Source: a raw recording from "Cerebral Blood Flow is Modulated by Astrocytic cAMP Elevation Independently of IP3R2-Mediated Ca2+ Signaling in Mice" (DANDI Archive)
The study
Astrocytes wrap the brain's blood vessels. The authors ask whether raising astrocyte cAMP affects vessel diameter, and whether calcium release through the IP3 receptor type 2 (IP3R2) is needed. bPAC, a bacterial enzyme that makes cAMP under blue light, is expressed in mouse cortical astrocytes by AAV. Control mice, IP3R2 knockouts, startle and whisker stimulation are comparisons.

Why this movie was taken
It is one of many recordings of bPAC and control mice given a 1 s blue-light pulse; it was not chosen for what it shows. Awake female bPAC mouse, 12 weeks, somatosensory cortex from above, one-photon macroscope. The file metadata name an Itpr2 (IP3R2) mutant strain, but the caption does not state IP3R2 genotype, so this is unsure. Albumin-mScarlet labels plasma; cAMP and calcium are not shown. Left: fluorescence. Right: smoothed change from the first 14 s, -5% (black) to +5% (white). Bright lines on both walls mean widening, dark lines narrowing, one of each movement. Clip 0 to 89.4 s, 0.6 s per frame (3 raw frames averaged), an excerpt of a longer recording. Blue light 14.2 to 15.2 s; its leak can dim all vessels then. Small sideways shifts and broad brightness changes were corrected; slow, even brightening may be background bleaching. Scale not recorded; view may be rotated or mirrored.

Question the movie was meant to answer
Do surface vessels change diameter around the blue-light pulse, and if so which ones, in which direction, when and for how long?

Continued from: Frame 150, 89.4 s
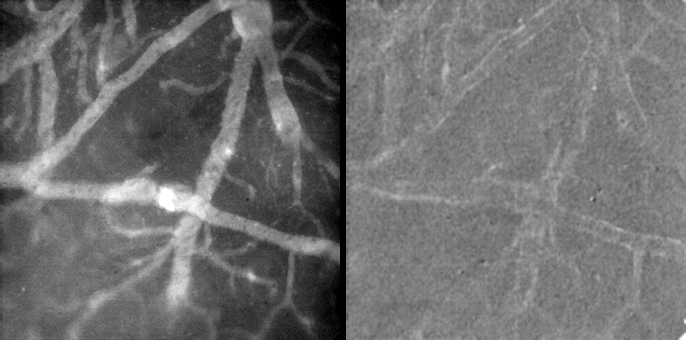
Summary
Smooth muscle sets pial artery diameter. Astrocytes could relax it by releasing vasoactive signals when bPAC raises cAMP, while veins mostly follow pressure and flow. Here two joined trunks and their side branches, probably arteries, widened and narrowed together. They first dilated spontaneously by about 10%, peaking at 6.6 s, and then by about 5 to 8% at light onset, peaking at 15.0 s, too early for a likely cAMP effect.

From about 19.2 s, 5 s after light onset, they dilated in waves of up to about 13% on the far crossing trunk and stayed wide on average until about 55 s, with deep troughs near 38.4, 46.2 and 51.6 s. The largest dilation ran from about 57 to 73 s, reaching 17 to 26% on the far and near crossing trunks, and was nearly gone by 77.4 s. Weak waves followed. The presumed vein widened slowly, by roughly 3 to 6%, and lagged the arteries. cAMP could have lowered arterial tone beneath vasomotion, but prolonged arousal or movement could look similar.

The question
The movie answers partly. Diameter changes are clear: the presumed arteries and several side branches widen, shown by paired wall lines, as at 67.8 s. Compared with the brief earlier dilations, those from about 19 to 77 s are longer and repeated, with peaks that are mostly similar or larger. The dilation at light onset is real but brief. Sustained narrowing is not seen. Venous widening is small and slow.

Whether the light, and through it bPAC, caused the dilation is not settled. Two control recordings with the same pulse also show arterial dilation within 1 to 3 s of light onset, so that part need not involve bPAC; arousal by the flash or direct relaxation by blue light (PMC5290324) could explain it. In the control that could be measured, little dilation remained at 19 to 38 s, whereas a second recording of this mouse again stayed wide for tens of seconds. But one other bPAC mouse was back near baseline by about 20 s, and that control dilated by about 20% near 80 s, so late dilation can occur without bPAC. There is no behavioural record. Diameter in micrometres and the role of IP3R2 cannot be judged.

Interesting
1. The arteries fluctuate together about every 4 s, for example near 29.4, 32.4 and 36.6 s and again near 59.4, 63.0 and 68.4 s, and small branches lead the trunks by about 0.3 s. This could be fast vasomotion or a shared drive that starts in small arterioles and spreads upstream. I am sure of the synchrony, less of the rhythm and of the lead, which is shorter than one frame. Faster imaging with pupil, whisker and locomotion tracking would test it.

2. The presumed vein and its tributaries brighten across their lumens about 1 s after the arteries widen (15.6 and 46.2 s), while the vein's width changes over tens of seconds. The first could reflect delayed changes in plasma fraction or filling, the second passive distension. I am fairly sure of both patterns, unsure of the causes. Two-photon imaging of labelled red cells and vein cross-sections would separate these.

3. The strongest dilations occur 45 to 54 s after light onset, although bPAC's cAMP signal halves in about 10 s in neurons (PMC8522238). Their start coincides with slight thinning of the vein and a small shift near the junction, so movement is a strong candidate; slow downstream signalling is another. I am sure of the timing but not of its link to light. Repeated trials with bPAC-negative controls, locomotion records and an astrocyte cAMP sensor would test it.

